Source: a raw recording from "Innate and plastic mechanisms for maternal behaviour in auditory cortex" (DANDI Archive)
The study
Mouse pups away from the nest emit ultrasonic distress calls, and virgin females can learn to retrieve them while co-housed with a mother and litter. The authors image calcium in excitatory or inhibitory neurons of the auditory cortex of female mice during tones, pup calls and calls morphed in tempo, to ask how much call sensitivity is innate and how experience and oxytocin shape it.

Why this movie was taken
It is one of many recordings collected to compare females with different pup experience. NV119 (C57BL/6) is a pup-naive virgin, never co-housed, a control for hearing calls under the microscope on three consecutive days; this is day 1. Prototypical calls (most common interval between syllables; file labels j5b, j6b) and a non-prototypical call (j1a) were played, but sound times are not stored. One grey panel, two-photon, in vivo: a calcium indicator (type not recorded) in excitatory neurons, brighter as calcium rises with firing. The clip is raw frames 638-871 of 1220, about 0.26 s apart, 0-59.14 s in clip time; 3-frame running mean (0.8 s), light smoothing, fixed contrast. No motion or bleaching correction; scale not recorded; view may be rotated or mirrored.

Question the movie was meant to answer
Do excitatory neurons in a naive female's auditory cortex change in brightness while pup calls are played, and if so, which cells and when?

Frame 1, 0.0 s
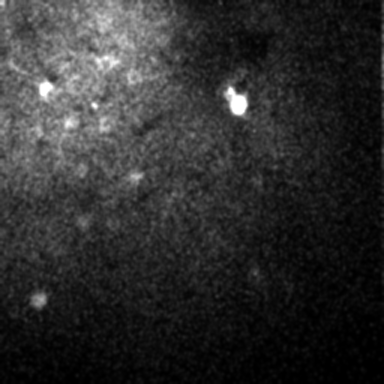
Excitatory neurons of the auditory cortex receive sound-driven input from the thalamus and from each other, while local inhibitory cells limit how many fire and for how long. When one of these neurons spikes, voltage-gated channels admit calcium, which binds the indicator and brightens the cell body. The signal typically outlasts the spikes by a good fraction of a second or more, so at this sampling a burst should appear as a quick rise and slower fade. The experiment asks whether the cortex of a female that has never lived with pups already answers their calls, and whether calls of typical tempo recruit particular cells.

At this moment most neurons are probably near rest: several cell bodies show only as faint rings with dark centres, as expected when the indicator stays out of the nucleus, and barely exceed the surrounding neuropil, the mesh of dendrites and axons. A few bodies are much brighter, notably a saturated, evenly filled one with a smaller bright neighbour. One frame cannot say whether these are firing, or simply hold much indicator or are unhealthy with chronically high calcium; only later changes can. Neuropil is bright on one side of the field and dim elsewhere, probably reflecting uneven expression or optical access, so quiet cells in the dim region could go unseen.

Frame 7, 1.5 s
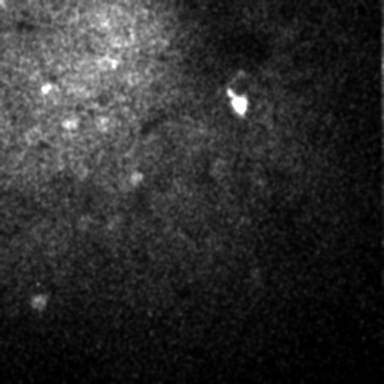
At least two excitatory neurons are probably clearing calcium after firing that began before the clip, while the tissue around them holds still. The saturated neuron starts to dim, and as its edges drop below the display ceiling its body looks smaller and less round. Its "smaller neighbour" then proves continuous with it, probably a proximal dendrite. In the dense neuropil, the bright cell with a thin process peaks at 0.3 s and fades, and its process, probably a dendrite, fades faster, as expected where a thin branch clears calcium sooner than a cell body.

Two smaller events suit brief calcium entry into single branches. A compact spot in the neuropil fades out by about 1.3 s, and a curved process lights up near 1.0 s for roughly a second. That is short for a cell body, and with the three-frame averaging it may span only one or two raw frames. A dip to another depth is a weaker explanation, because the ring-like neurons and the filled bodies keep their brightness and most keep their outlines. No response shared across the field is seen.

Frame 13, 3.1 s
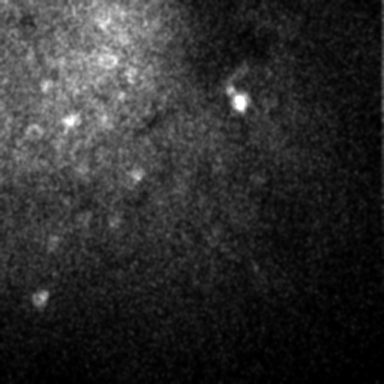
A branching set of thin processes, probably dendrites of one neuron, takes up calcium in a single brief event. From 2.0 to 2.6 s two processes converging on a bright spot, plus two more spots farther across the neuropil, brighten and fade together. In other cortex, calcium transients spread through the apical branches of one pyramidal neuron almost as a unit (PMC6974354), which would explain separate pieces acting as one. The event lasts about a second and may come from one or two raw frames, so a short dip in depth cannot be wholly excluded. However, most ring-like and filled neurons keep their outlines and brightness while it happens, which movement would not allow.

The whole field then slides sideways near 2.8 s by a fraction of a cell width, and this helps make the saturated cell look rounder. That neuron and the cell with the thin process keep dimming smoothly through the slide, as calcium clearance should. The filled neuron nearest the latter gains only about a tenth, too little to call activity.

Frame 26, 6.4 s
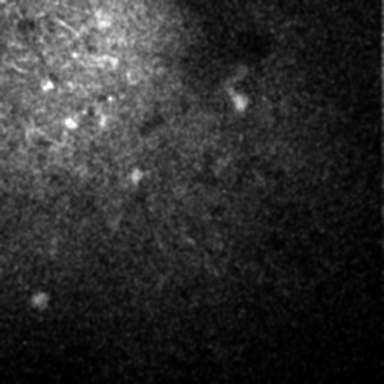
Several neurons and branches now fire in turn, so activity here is sparse but real. The distant isolated neuron brightens to a peak at 4.4 s and then declines over seconds, a rise and slower fall typical of calcium entry and clearance. An isolated neighbour gives a small, brief rise at 3.6 s. The saturated neuron keeps dimming without interruption and leaves saturation by about 5.4 s.

At 4.6 to 5.4 s a cluster of compact spots in the dense neuropil, probably dendrites cut in cross-section, rises together. Most halve within about a second, while one farther off takes nearly two seconds. Shared timing suggests branches of one or a few neurons. The site of the cell with the thin process also brightens, at 4.9 s and again at 6.4 s, when new thin processes light up across the neuropil.

The tissue does jog briefly at 4.1 to 4.6 s, blurring rings and filled bodies alike, but they recover within about half a second. The spots outlast that jog and fade at their own rates, so movement cannot explain them. No event involves the whole field.

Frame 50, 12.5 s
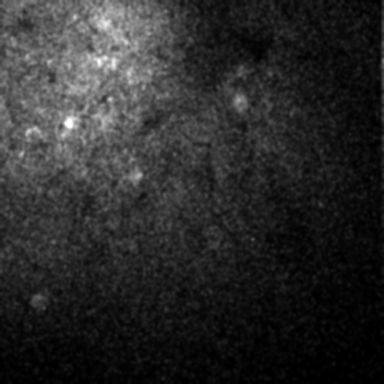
Calcium is being cleared from neurons that fired earlier, with a few fresh events on top. The saturated neuron falls to a faint body, in a slow decay with a time constant of several seconds. The distant isolated neuron gives a second rise at 7.2 s and then fades. The site of the cell with the thin process fades too. Bleaching cannot explain these falls, because the compact bright body and the ring-like neurons stay at the same level. Such slow decays may mean firing that tapers off rather than stops at once.

At 11.0 to 11.3 s two compact spots flare, one beside the compact bright body and another at a site already lit near 5.4 s, and both fade over about a second. Two other sites from the 5.4 s cluster light up again with them, so the same branches probably fired twice, as a fixed set of dendrites of one neuron would. The rings' small changes of outline here are no larger than photon noise produces. There is no shared response to calls.

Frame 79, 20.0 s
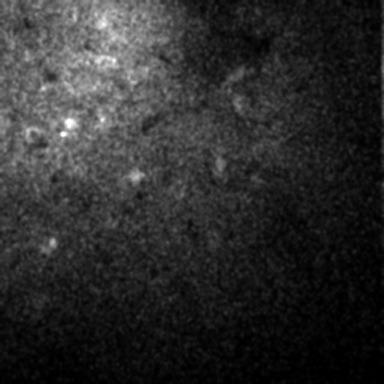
A succession of neurons and dendrites takes up calcium one after another, each on its own timetable. At 13.8 s a compact spot at the site of the cell with the thin process brightens and halves in about 2 s. At 15.1 s the branching processes seen at 2.3 s light up again, with the same two distant spots, so this is a repeat event in one set of branches and not a chance section.

In the dim region a barely visible oval neuron begins to fire after 15.1 s, doubles in brightness by 16.1 to 16.9 s, and decays over several seconds. The elongated body beside the saturated neuron, probably a neighbouring cell, doubles at 15.9 s and fades over a similar time. A thin process nearby, probably a dendrite, brightens twice, near 15.1 and 17 s. These onsets fall within about 1.5 s of one another, perhaps from shared input, while the distant isolated neuron fades to its faintest.

By 20.0 s the spot beside the compact bright body fires again and an isolated neuron starts to brighten. Nearby rings and filled bodies stay recognisable, which favours firing over movement. Without sound times, none can be tied to calls.

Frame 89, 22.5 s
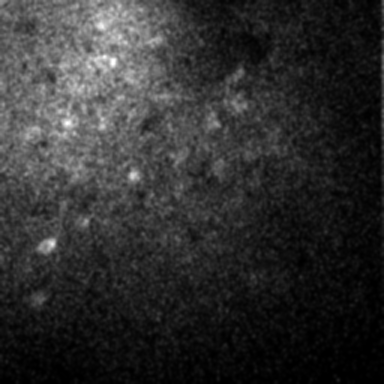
Two isolated neurons fire in overlapping bouts, and the interval ends with a brightening shared across the field. The nearer isolated neuron peaks at 20.2 to 20.5 s at about two and a half times its resting level, sinks until 21.8 s, then climbs again. The distant one rises from 20.7 s, peaks at 21.5 s and fades. Their alternation had looked like a tilting section, but each rises fast and falls slowly at a fixed site, as separate bursts would. The spot beside the compact bright body meanwhile decays from its flare.

From 22.0 to 22.5 s the neuropil brightens everywhere, by about 7% where it is dense and up to about 15% elsewhere. A neuron beside the saturated one and a small neuron in the dim region brighten with it. Neuropil signal reflects many dendrites and axons at once, so this could be synchronous activity, evoked by sound or by a change in arousal. A brief tissue displacement blurs the fine structure at the same moment and may contribute, so the shared event is plausible but not secure.

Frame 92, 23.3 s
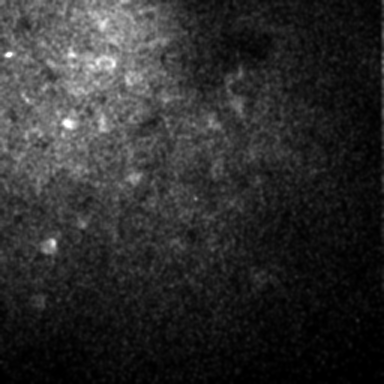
The shared brightening subsides while a few neurons go on signalling, so a widespread swell is giving way to sparse activity. The neuropil starts falling back after 22.5 s. Against that, the nearer isolated neuron reaches about three times its resting brightness at 22.8 s and only then begins a graded fall, and the neuron beside the saturated one stays bright. A faint neuron far out in the dim region peaks at 23.0 s. A compact spot at the field's margin and another beside a ring-like neuron, probably dendrites in cross-section, become intense by 23.3 s.

The displacement at 22.5 s was brief: the compact bright body dims slightly and regains its level by 23.0 s, and a ring that had blurred is sharp again by 23.3 s. Its recovery therefore marks the tissue coming back to rest. The neurons that remain bright after that return are better explained by calcium entry. Shared input followed by separate decays would suit a sound or a moment of arousal, but nothing in the movie identifies either.

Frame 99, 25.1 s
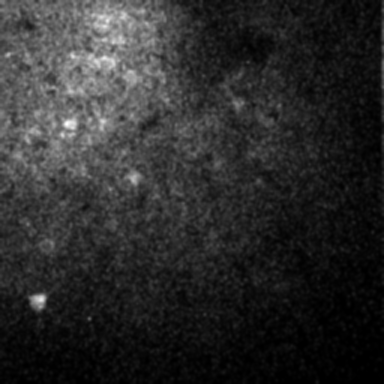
Activity passes between neurons here, with clear calcium rises and falls at fixed sites. Two spots beside the ring-like neuron, at places that also lit up near 5.4 s, peak at 23.8 to 24.1 s and halve within about a second. The spot at the field's margin that appeared by 23.3 s follows the same course. The repeat at the same places suits dendrites that belong to one firing neuron. The neuron beside the saturated one begins its decay after 23.8 s.

As the nearer isolated neuron decays, the distant one surges from 23.8 s to its brightest level by 25.1 s, about five times its resting brightness. That large rise over little more than a second is among the strongest signs of firing so far, and its filled outline stays in place. The ring's apparent irregularity at 24.1 s comes from the bright spots touching it. The neuropil has meanwhile dropped back to or slightly below its usual level, so this surge is one cell's activity and not a shared response.

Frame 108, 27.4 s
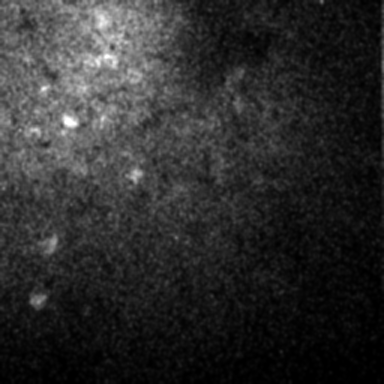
Three neurons signal in turn, each at its own site. The distant isolated neuron clears calcium after its surge, its signal halving over about two and a half seconds. The oval neuron in the dim region, which fired near 16 to 17 s, fires again: it brightens within half a second, peaks at 25.9 s and loses most of the gain by 27.1 s. The return of the same outline at the same place argues for a repeat burst over a passing section.

By 27.4 s the nearer isolated neuron is rising once more as a crescent, which is this cell's cytoplasm seen around its nucleus. It brightens while the distant neuron fades, but each has its own rise and decay, so the contrast is between two cells' firing histories.

The compact bright body fluctuates by about a tenth with no transient shape, within its usual noise, and the ring-like neurons are steady. These excitatory cells are therefore active one at a time, with no response shared across the field.

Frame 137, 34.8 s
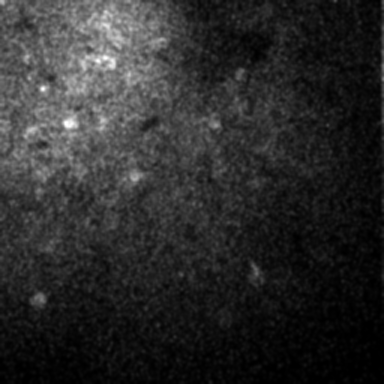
Several neurons fire within about a second and a half near 32 s, the densest burst of activity in this interval. Before it, the nearer isolated neuron fades and a spot at the site of the cell with the thin process flares at 27.9 s. Then at 32.0 s the branching dendrites light up for the third time, with the same two distant spots. The neuron beside the saturated one climbs from 31.5 s to about three times its resting level at 32.8 s and decays over the next seconds. The spot at the thin-process cell's site flares again near 32.5 s, and the distant isolated neuron, after a long decline, rises to a peak at 33.0 s. Another thin neuropil process brightens near 30.7 and 33.5 s, and a faint neuron in the dim region peaks at 34.8 s.

The neuropil rises by about 4 to 5% at 32 s, so some input may be shared, from calls, arousal or local recurrent excitation. Most neurons stay silent through it. The dark gap, probably a vessel, varies no more than photon noise, and the filled and ring-like bodies hold their level, which argues against a jump in depth.

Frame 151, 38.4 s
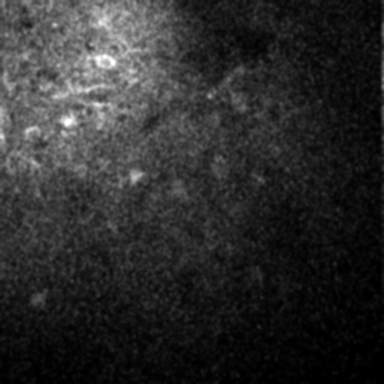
Activity is sparse at first and then dendrites begin to light up across the dense neuropil. The faint neuron of the dim region and the neuron beside the saturated one clear calcium after their recent bursts, and the distant isolated neuron keeps fading over several seconds.

The spot beside the compact bright body fires for the third time: it peaks near 37.4 s, about doubling against its surroundings, and is largely gone by 38.4 s. The same place flared at 11.0 and 20.0 s with a similar course while the bright body beside it barely changed, so this is probably a dendrite that belongs to another neuron. From 37.9 s several thin processes emerge together and two structures at the margin of the field start to brighten, which suits calcium spreading through the branches of an active neuron. A process crossing the plane is less likely, since a nearby neuron shows a complete ring and the filled neuron at the neuropil's edge stays bright. The oval neuron rises only slightly. No field-wide response to calls is seen.

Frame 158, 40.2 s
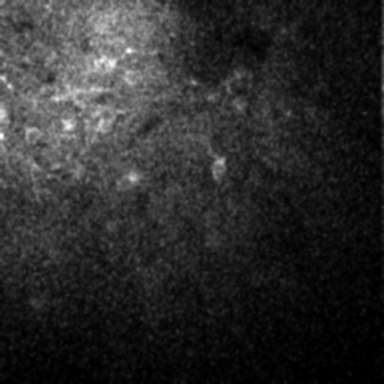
A prolonged calcium event fills a set of dendrites, and a neuron in the dim region starts to fire as it wanes. Paired, nearly parallel processes in the neuropil stay bright from 38.4 to 39.7 s, together with other thin processes, a compact spot near the dark area that peaks at 38.9 s, and two structures at the field's margin that are still climbing. Their overlapping rise and plateau suit branches of one or a few strongly active neurons. Each lasts longer than the brief branching events at 2.3, 15.1 and 32.0 s.

At 39.9 s the oval neuron, which fired near 16 to 17 and 25.9 s, brightens sharply around its dark nucleus, and by 40.2 s it shows a thin process, probably a dendrite. Calcium filling cell body and dendrite within two or three frames is what a burst should do, and this is the cell's third. The small distortion of the neuropil ring coincides with bright processes and a spot beside it. The distant isolated neuron fades close to its resting level. Without sound times, the burst cannot be tied to a call.

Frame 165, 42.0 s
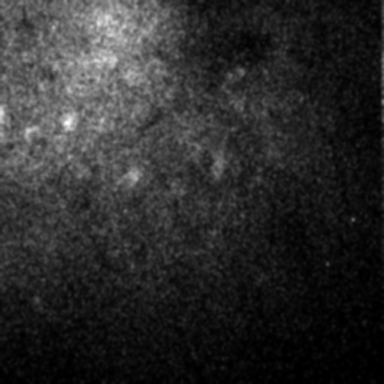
The oval neuron now clears its burst: it peaks at 40.5 s at about twice its resting brightness and halves over about 2 s. Its dendrite-like process disappears sooner, by 40.7 s, as expected of a thin branch with little volume and much membrane to pump calcium out. As the cell dims, its outline sinks into photon noise, so its ragged look at 42.0 s does not require a change of section.

The parallel neuropil processes fade together and are largely gone by 41.5 s, which completes a slow event of about four seconds. The two structures at the field's margin are bright until about 41 s and then fall too, so they may be bodies or thick branches of the same neurons. The compact bright body dips by roughly a fifth at 40.5 s and returns to its usual level by 41.0 s, so its apparent brightening is a recovery and not a response; a slight tissue shift at that time may have caused the dip. Other neurons stay quiet, and there is no shared response to calls.

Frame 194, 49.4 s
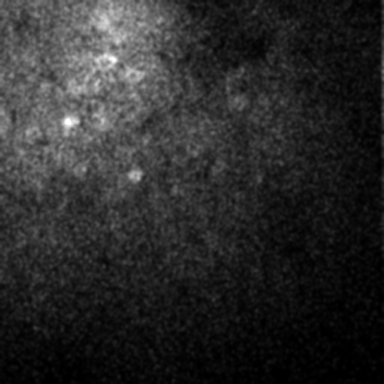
The branching dendrites fire a fourth time and then the visible neurons fall quiet for several seconds. Near 43.6 s the two processes converging on a spot and the two spots beyond it brighten together, in the same arrangement as at 2.3, 15.1 and 32.0 s and a little longer, then vanish by 44.5 s. Four repeats at irregular intervals of about 11 to 17 s, with most ring-like and filled neurons unmoved, point to recurrent calcium events in one neuron's branches. The cause could be spontaneous firing or sound; nothing here separates them.

The oval neuron fades to its resting level by about 45 s, and the structures at the field's margin decay over several seconds. From 45 to 49.4 s no cell body shows a rise and decay; only a small spot flares near 47.9 s. The rings stay recognisable and the compact bright body stays bright, so this silence is not a loss of focus. It fits a population in which most excitatory neurons rarely fire: in awake rat auditory cortex, sounds typically drive fewer than 5% of neurons strongly at any instant (PMC2214813).

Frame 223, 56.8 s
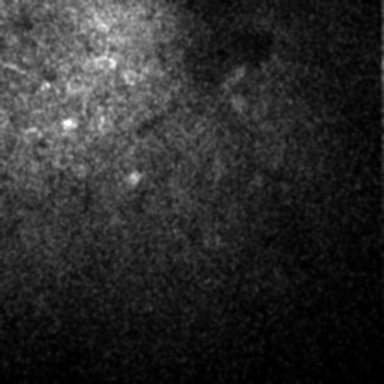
The visible neurons remain mostly quiet, with brief events in one process and one cell. A thin process in the dense neuropil, at the place where the bright cell's process ran at the start, is faint at 50.2 to 50.7 s, clear near 54.5 s and again at 56.6 to 56.8 s, with a compact spot at its end. Its return along the same path suits repeated calcium entry into one dendrite or axon, although the first of the two clear events overlaps a small tissue shift at 54.8 to 55.3 s that blurs the fine structure. The second does not coincide with such blurring.

In the dim region the paired structures are the once-saturated neuron and the elongated cell beside it. The once-saturated neuron stays at its low resting level throughout. Its neighbour rises by about half near 56.1 s, a small event like a weak version of the one at 15.9 s, so the two cells act independently.

The ring that seems to close and flatten varies about as much as photon noise allows, apart from that shift. The compact bright body and the filled neuron keep their brightness. No shared response appears.

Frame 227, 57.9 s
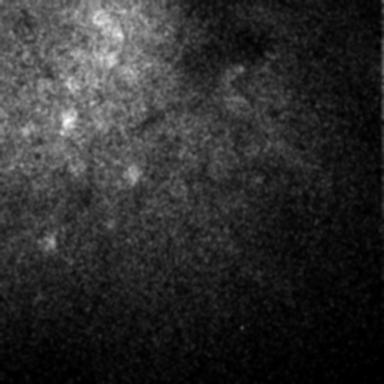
An isolated neuron begins a strong burst just as the tissue jogs and the neuropil brightens. This is the nearer isolated neuron, which fired at 20.2, 22.8 and 27.6 s: at rest until 57.6 s, it doubles by 57.9 s. Its own history of fast rises and slow falls at this place makes calcium entry the likeliest cause.

From 57.3 to 57.9 s the field slips sideways by a fraction of a cell width, and both steadily bright bodies elongate together while rings smear, as averaging over a moving tissue would produce. At the same time the neuropil outside its densest part brightens by about 8 to 10%. As at 22.5 s, movement and a widespread rise coincide. Brief whole-body twitches go with arousal signals and modulate auditory cortical neurons in other mice, and sounds can trigger similar ones (PMC13326863), so a twitch is one guess for both; a purely optical effect of the shift is another. The thin neuropil process has mostly faded by 57.3 s.

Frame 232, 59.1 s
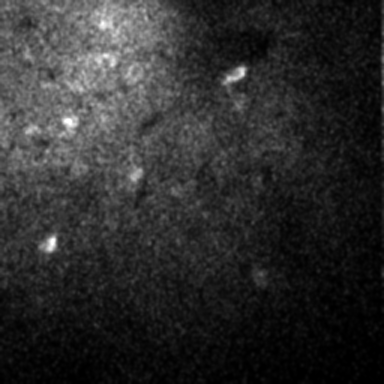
Two neurons fire strongly in close succession, the clearest paired activity of the interval. The nearer isolated neuron peaks at 58.4 s at about four times its resting level and has begun to fall by 59.1 s. The elongated cell beside the once-saturated neuron starts to rise by 58.1 s, peaks at 58.9 s at about three times its resting level and is just starting to fall. A faint neuron far out in the dim region brightens in the last half second. The once-saturated neuron, directly beside the elongated cell, stays dark, so this is selective firing and not a patch of tissue coming into focus.

The tissue is settling as this happens: the arc-shaped neuron and another ring re-form and the compact bright body rounds up. Settling explains those recoveries, but not several-fold rises in cells that were quiet in the same plane a few seconds earlier.

The onsets follow the neuropil rise at 57.9 s by less than a second, so shared drive from a sound or arousal is possible. Neither is recorded here, and the clip ends before the decays can be followed.

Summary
Excitatory neurons of the auditory cortex admit calcium when they spike, and the indicator brightens. Over this minute a handful of neurons and dendrites did so repeatedly, mostly one at a time, while most visible cells stayed flat. The saturated neuron declined from 0 s to a faint level by about 20 s. The distant isolated neuron peaked near 4.4, 21.5, 25.1 and 33.0 s. The nearer one, also seen as a crescent, fired at about 3.6, 20.2, 22.8, 27.6 and 58.4 s. An oval neuron fired near 16 to 17, 25.9 and 40.5 s, the cell beside the saturated neuron at 15.9 and 58.9 s, and another neuron nearby at 22.5 to 23.8 and 32.8 s. One set of branching dendrites lit up as a unit at about 2.3, 15.1, 32.0 and 43.6 s.

Movement is a minor part of this. The inactive structure looks almost as alike three minutes-of-the-clip apart as it does within one second, apart from brief jogs near 4.4, 22.5, 54.8 and 57.6 s. Rises at fixed sites are fast, falls slower, and steady cells show no matching change.

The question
Yes, excitatory neurons in this naive female change in brightness during a recording in which calls were played, and the cells and times are those above. Whether calls caused any of it cannot be told, because sound times are not stored. The neuropil also brightened across most of the field near 22.5 s, by 7 to 15%, and more weakly near 32 and 58 s, with some neurons joining in. Those are the best candidates for shared drive, but the first and last coincide with a jog of the tissue.

Sparse firing is what sounds evoke in awake rat auditory cortex, where fewer than 5% of neurons are strongly driven at any instant (PMC2214813), but spontaneous firing would look the same. The clip neither shows nor rules out innate call sensitivity or a preference for call tempo.

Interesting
First, the branching dendrites fire together four times, at intervals of about 11 to 17 s, each for about a second. They probably belong to one neuron, as apical branches in visual cortex act almost as a unit (PMC6974354). Their co-activity is fairly certain, their owner and trigger are not. Faster imaging, a stack in depth and sound times would show whether the events are dendritic spikes and whether calls drive them.

Second, neuropil brightening and tissue jogs coincide near 22.5 and 58 s. Brief twitches accompany arousal, can be triggered by sound and modulate auditory cortical neurons in other mice (PMC13326863). This could make a call appear to drive neurons through movement; that link is a guess here. Similar neuropil swells occur in other recordings from this mouse. Face and body video aligned with the sounds, and a calcium-insensitive second label, would test it.

Third, the compact bright body and the filled neuron at the neuropil's edge stay bright with no clear transient. They may hold excess indicator: in other cortex, neurons with indicator-filled nuclei respond more weakly (PMC9699699). Their steadiness is certain, its cause is not. Measuring nuclear indicator and testing tone responses over the three days would help.

